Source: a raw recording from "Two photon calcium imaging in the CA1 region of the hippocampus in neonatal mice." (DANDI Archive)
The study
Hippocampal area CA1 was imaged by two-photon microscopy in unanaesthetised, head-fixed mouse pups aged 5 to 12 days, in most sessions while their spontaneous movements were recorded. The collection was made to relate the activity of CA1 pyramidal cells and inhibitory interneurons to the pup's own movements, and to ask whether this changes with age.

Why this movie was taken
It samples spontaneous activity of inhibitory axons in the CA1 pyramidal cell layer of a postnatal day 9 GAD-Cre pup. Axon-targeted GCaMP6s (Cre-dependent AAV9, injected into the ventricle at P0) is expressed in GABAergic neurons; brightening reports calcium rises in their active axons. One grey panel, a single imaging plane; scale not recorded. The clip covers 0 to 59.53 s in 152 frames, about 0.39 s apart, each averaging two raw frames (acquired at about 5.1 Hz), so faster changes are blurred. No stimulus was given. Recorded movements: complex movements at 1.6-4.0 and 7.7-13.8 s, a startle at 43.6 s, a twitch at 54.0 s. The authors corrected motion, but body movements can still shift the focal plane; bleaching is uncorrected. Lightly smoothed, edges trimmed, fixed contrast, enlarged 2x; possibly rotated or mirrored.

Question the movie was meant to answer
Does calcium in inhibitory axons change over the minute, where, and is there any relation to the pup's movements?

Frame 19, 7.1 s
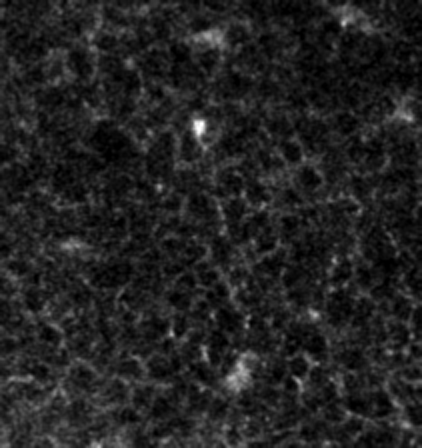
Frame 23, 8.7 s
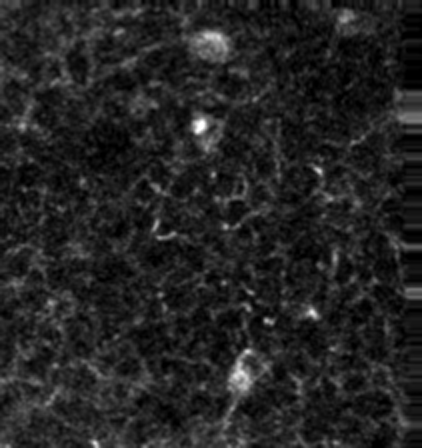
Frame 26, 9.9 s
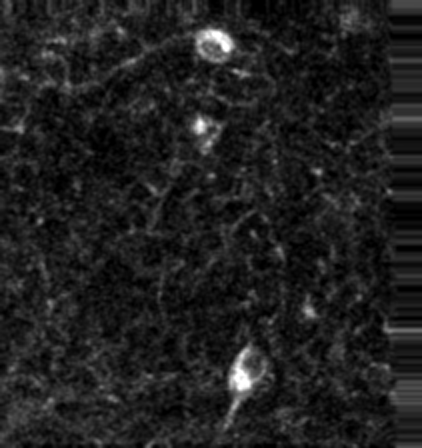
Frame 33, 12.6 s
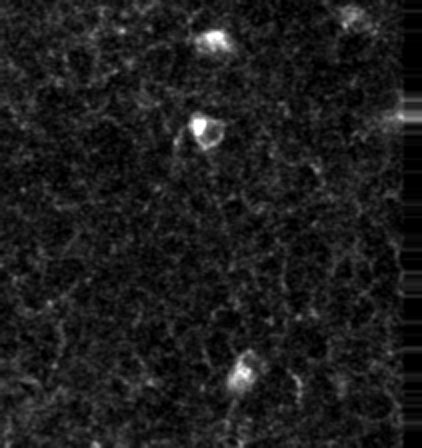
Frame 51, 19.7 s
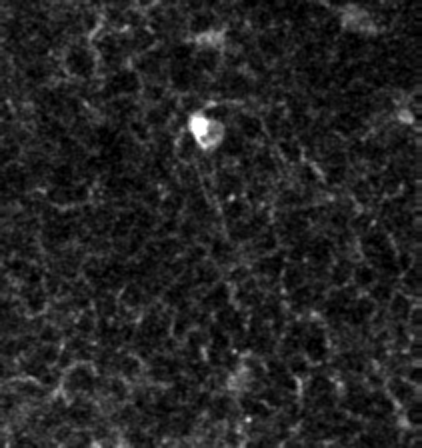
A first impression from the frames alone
Two recurring boutons join different, partly non-overlapping sets of shared bursts. Seen: the bead below and left of the ring-shaped soma is distinct at 7.1-8.3, 22.1 and 35.1-41.8 s, but is not evident at 28.8 or 59.1 s. The varicosity on the right is bright near 7.5, 20.5, 28.4, 41-45 and 58.3 s, but dim at 35.5 and 39.8 s, when the bead is bright and the field strongest. The bead appears both when the ring-shaped soma shows its rim (22.1 s) and when the rim is nearly lost (35-40 s), so one focal depth does not easily explain it. Inference: the field-wide rises may be made by changing sets of interneurons, so different pyramidal somata could be inhibited in successive bursts.

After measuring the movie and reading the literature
Two inhibitory nerve swellings follow different bursts
In one minute from a nine-day-old mouse pup's hippocampus, a small bead and a larger swelling on inhibitory nerve fibres brightened together three times and separately several times, but most of the swelling's own events were shared by only a minority of the other fibres.

Inhibitory processes in the pyramidal layer of this P9 pup brighten repeatedly, and the first reader proposed that two boutons join different, partly non-overlapping sets of shared bursts. The difference between the two is real. That the events are all shared bursts is not.

Scored against the frames just before each event, the bead and the varicosity rise together in 3 of 9 windows (7.5, 20.5, 28.4 s). The varicosity rises alone in 2 (42.9, 58.4 s), the bead alone in 3 (35.5, 39.5, 53.4 s), and 57.0 s is borderline for the bead. An earlier scoring against distant troughs made the bead seem to join everything; it does not, since it is decaying at 42.9 s. The reader's remark that the bead is not evident at 59.1 s is wrong as to visibility.

The bead follows the majority (r with field 0.90, against 0.36). Of 131 non-somatic spots, 52-84 join at 20.5, 35.5, 39.5 and 53.4 s, but only 17, 11 and 11 join the varicosity at 28.4, 42.9 and 58.4 s. Most of its events are therefore minority events, and the field mean is falling across 42.9 s.

Focus shift is disfavoured, not excluded. Surroundings look alike in on and off events (0.85-0.88, against about 0.4 for the plane displaced by movement), and shape components of the surroundings do not predict the spot. Yet that test only detects displacement reliably from about 20-40% admixture, and raw local components do predict the spot at 0.59-0.64. Averaging two raw frames blurs fast onsets and could merge close events, but cannot create opposite responses at two places in the same frames. The single plane hides the rest of each axon, and a one-minute excerpt leaves only five varicosity events.

The likeliest cause, about 60%, is that the two swellings belong to differently recruited inhibitory neurons. Against it, none of the other 130 spots shows the varicosity's pattern, and the best partner shares 2 of its 5 events, so local calcium in a short stretch of process remains at about 20%. The varicosity is also larger than the bead and may not be a bouton. Inhibition of different pyramidal cells is untested.

The other axon movie contains spots unrelated to the field mean, but the full test was not run there and focus was mostly uncontrolled. The source passages pool axon branches around movement and mention clustering. Single GABAergic boutons of differing population coupling are known in adult visual cortex (PMC13096637). What remains is one example in neonatal CA1.

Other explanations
(a) Focal-depth change: about 12%. For: body movement displaces the plane at 8-12 s, the 7.5 s event abuts that movement, raw components predict the spot, and small shifts would escape the shape test. Against: alike patches on and off, and sharp events at 20.5 and 28.4 s with no recorded movement.
(b) Calcium confined to a short stretch of process rather than cell firing: about 20%. For: no other spot of 130 shares the pattern and the signal is limited to about 40 px. Against: the rest of that axon may lie out of the plane.
(c) Rest, about 8%: neuropil spill, overlapping processes, or noise. Spill is unlikely, because the ring was subtracted and at most 4.5% of 400 random spots match the varicosity's call-10 rises in its events; noise is excluded by z of 10 or more in 5 events.
Separate question, not exclusive of these: the varicosity may not be a bouton (about 35%). It is 13.5 x 8.5 display px, against 7.4 x 6.5 for the bead, and somata are labelled too.

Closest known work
PMC13096637 (opened in passages): the nearest opened. Single GABAergic boutons in V1 of 3-8 month mice differ in coupling to local population activity. Same kind of heterogeneity; differs in region, age and the amyloid setting. Left as new: only an example in P9 CA1.
PMC9363116 (opened in passages): same dataset; pooled movement-triggered axon signal and a branch-clustering method, no per-bouton participation in the passages read.
Modol et al. 2019, Neuron (not opened and not found by search; known as cited by the source): assemblies of perisomatic GABAergic neurons in developing barrel cortex, probably the closest concept.
PMC3693093 (abstract only): structural appearance and disappearance of inhibitory boutons in CA1 cultures; not calcium.

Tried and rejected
The nested reading (bead joins all events) came from distant baselines and was withdrawn after local baselines. The remote hook as same-axon partner was withdrawn (2 of 5 events shared). Local PCs from 18-70 px predict the varicosity at 0.85, but include its own process; 35-110 px raw 0.59-0.64, shape-only -0.39 to 0.19. Positive control: shape components track field match to the mean at r 0.93-0.95 over all frames and 0.75-0.76 in late frames, but injected displacement of 10% is missed, 20% is found only with 8 components, and 40% is found with 4 or 8. Movement: the varicosity's 20.5 and 28.4 s events have no recorded movement, the 42.9 s event starts about 41 s, before the 43.6 s startle, and the 54.0 s twitch has no response.

